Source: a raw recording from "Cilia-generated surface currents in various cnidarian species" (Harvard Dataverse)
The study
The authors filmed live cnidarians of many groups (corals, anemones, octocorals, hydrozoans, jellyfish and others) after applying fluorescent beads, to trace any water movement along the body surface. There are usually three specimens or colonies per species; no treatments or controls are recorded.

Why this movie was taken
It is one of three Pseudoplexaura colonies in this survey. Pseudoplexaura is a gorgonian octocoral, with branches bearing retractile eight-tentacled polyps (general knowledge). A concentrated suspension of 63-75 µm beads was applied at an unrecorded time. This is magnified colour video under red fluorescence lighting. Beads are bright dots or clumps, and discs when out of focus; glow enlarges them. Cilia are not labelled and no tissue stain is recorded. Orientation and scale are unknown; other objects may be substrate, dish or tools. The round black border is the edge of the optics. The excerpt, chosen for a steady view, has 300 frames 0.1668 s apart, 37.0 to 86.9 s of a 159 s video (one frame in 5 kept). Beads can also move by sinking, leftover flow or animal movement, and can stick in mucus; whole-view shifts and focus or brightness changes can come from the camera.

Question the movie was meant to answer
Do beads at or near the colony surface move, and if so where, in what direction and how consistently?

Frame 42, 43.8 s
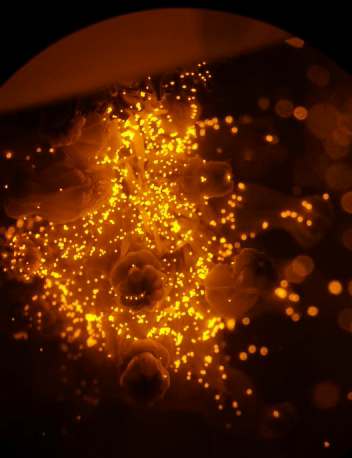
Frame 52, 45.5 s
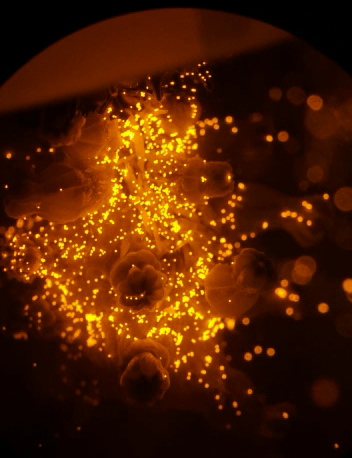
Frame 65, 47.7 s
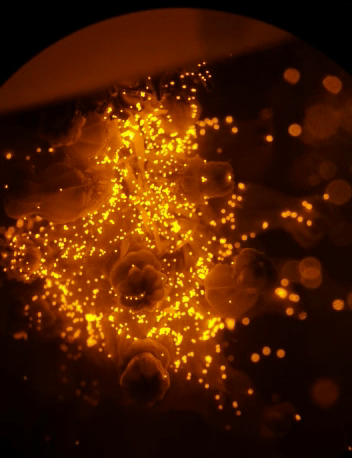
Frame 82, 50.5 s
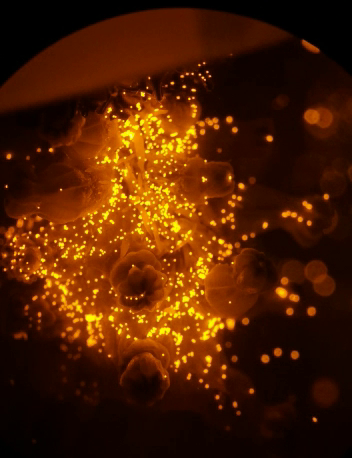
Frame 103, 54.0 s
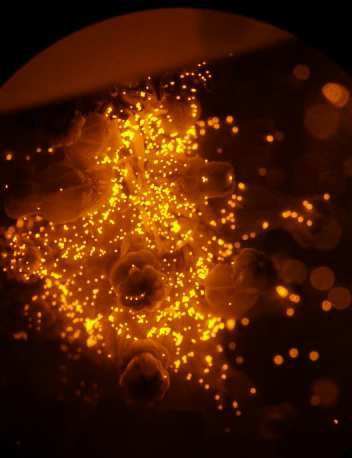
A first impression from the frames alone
Water leaving the flank stretches at a nearly constant rate, as in a diverging flow. Seen: the gap between the innermost and outermost bead grows roughly 1.8-fold from 44.0 to 55.5 s (my estimate from the close-ups), in similar proportion in both halves, or about 0.05 per second. Speed rises almost linearly along the row and extrapolates to zero near the colony margin. The notes read this as drag beside still tissue. Drag alone explains slow water near the wall, but beads that keep separating along their own travel direction suggest extensional flow. Together with upward flow above the colony and downward flow over its face and lower side, this could be water arriving along the viewing axis and spreading, or rising from beneath. Inference: local heating, dish circulation or distributed ciliary pumping could each do it.

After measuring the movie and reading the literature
Stretching outflow beside a gorgonian, cause untested
Three loose beads drifting away from one soft-coral branch really do spread apart at about 5% per second in water that is slowing early in the clip; the cause was not tested, but the source study found no surface cilia or surface currents in this coral, so leftover or convective water motion is likelier than the animal.

What could not be tested comes first: there is no dead-colony, lamp-off or depth-scan control, so the cause of this flow is inferred.

Beside one branch of the gorgonian Pseudoplexaura, three of three tracked beads leave the lower right flank in a row and separate. The gap grew 1.82-fold between frames 43 and 112, at 0.053 per second, similarly in both halves and both sub-gaps. Equal blur at each moment argues against a large depth difference, and each bead accelerates. The view did not drift and a stuck bead kept its size. Two details need correcting: the instantaneous strain rate falls to about 0.042 per second, and speed extrapolates to zero 25-35 pixels inside the lit colony edge.

Shear past still tissue is not enough. In-line pairs separate along their travel in 9 of 9 cases, and twenty flank tracks give an in-plane divergence of 0.048 per second, 90% range 0.033 to 0.064. Controlling for blur gives 0.040, and the value after frame 120 is lower, 0.023. If beads follow the water, it must arrive from above or below; that is inference.

The flow also slows, but only early in the clip. On this flank 16 of 20 same-place pairs are slower later: 15 of 16 when the first bead passed before frame 100, 1 of 4 afterwards. The three beads' time lag grows from 31.5 to 53.8 frames, so they are not in one steady stream; in these three alone, changing depth explains the slowing almost as well as time.

Repetition is partial. In-line pairs separate in 2 of 2 and 12 of 15 cases in the other colonies, but only 2 of 13 tracks accelerate in colony 2, and slowing in colony 3 is weak, 39 of 64 pairs.

The nearest paper, PMC13111671, is the source: it reports no surface currents in Pseudoplexaura and no extending surface cilia. It also describes bead suspension pipetted 1-5 millimetres above specimens in 1-2 centimetres of water, settling at up to 1 centimetre per minute, though filming began once the water had settled. My crude scale puts bead speeds below that settling limit, so tracer drift is comparable with the motion itself. What remains new is only the strain and early slowing of loose beads.

I judge a non-ciliary background flow likeliest: mainly leftover or suspension-driven motion about 45%, mainly convection about 35%. The early slowing favours the first, the late persistence the second. The stretching is real, and sampling or cropping could not create it; it probably reflects the experiment and not the animal.

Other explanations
1. Persistent thermal, evaporative or dish convection (about 35%). For: outflow lasts to frame 300, late plateau, shallow open water and bright light. Against: early slowing and turning at fixed places. Untested.
2. Wall drag (shear) alone (about 6%). For: near-tissue beads slowest. Against: 9/9 in-line pairs separate along travel and divergence is positive.
3. Sinking alone (about 6%). For: 3-6 px/s is roughly 60-120 um/s if 3.2 px is one 63-75 um bead (crude), below the allowed 167 um/s; A-C blur while D and E sharpen. Against: equal sinking would not stretch a row. It may still add.
4. Surface cilia (about 2%). Against: source reports none on Pseudoplexaura and no surface current.
5. Polyp or gastrovascular expulsion (about 5%). For: internal cilia reported in octocorals. No jet or pulsing noticed, but not measured.
6. Camera or focus artefact (<1%): checks.

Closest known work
PMC13111671 (opened) is nearest: same dataset, genus and beads; reports no surface current or cilia in Pseudoplexaura. Left as new: only the strain, divergence and early slowing of loose off-surface beads, which do not contradict it. PMC13319206 (opened by keyword): black-coral ciliary flow by PIV; ciliated, different group. PMC7200650 (abstract only): ciliary vortices in a stony-coral boundary layer. PMC10038146 (abstract only): flow between gorgonian branches and polyps, external flow. PMC9491711 (abstract only): sideways spread of dense particle-laden water; physical analogue at a far larger scale.

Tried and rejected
Rejected: view shift (imposed-shift control); focus change over frames 43-112 (bead F); large depth difference among A-C at one time; one steady stream (growing lag); height instead of time (rms 0.194 vs 0.116). Not rejected: depth instead of time for A-C alone (0.127 vs 0.116). Set aside: falling whole-field median speed (6.0 -> 1.8 px/s), because fast beads leave the view first.
Processing: the 1-in-5 sampling, crop and the 37-86.9 s excerpt of a 159 s video cannot create the separation of individually tracked beads; 0 identical consecutive frames. The steady-view excerpt does limit the slowing claim, since earlier and later flow were not seen. Projection flattens depth, so in-plane divergence is not full divergence. Time-scale assumes real-time 29.97 frames/s; the paper gives 24, so rates per second could be scaled by up to 20%, ratios unaffected. The tracker favours well-separated bright beads.
Against the reading, collected: blur explains A-C nearly as well; late pairs 1/4 slower; colony 2 tracks 2/13 accelerating; colony 2 blur-matched pairs 0/1 slower; colony 3 only 39/64 slower; blur-matched main 15/20.

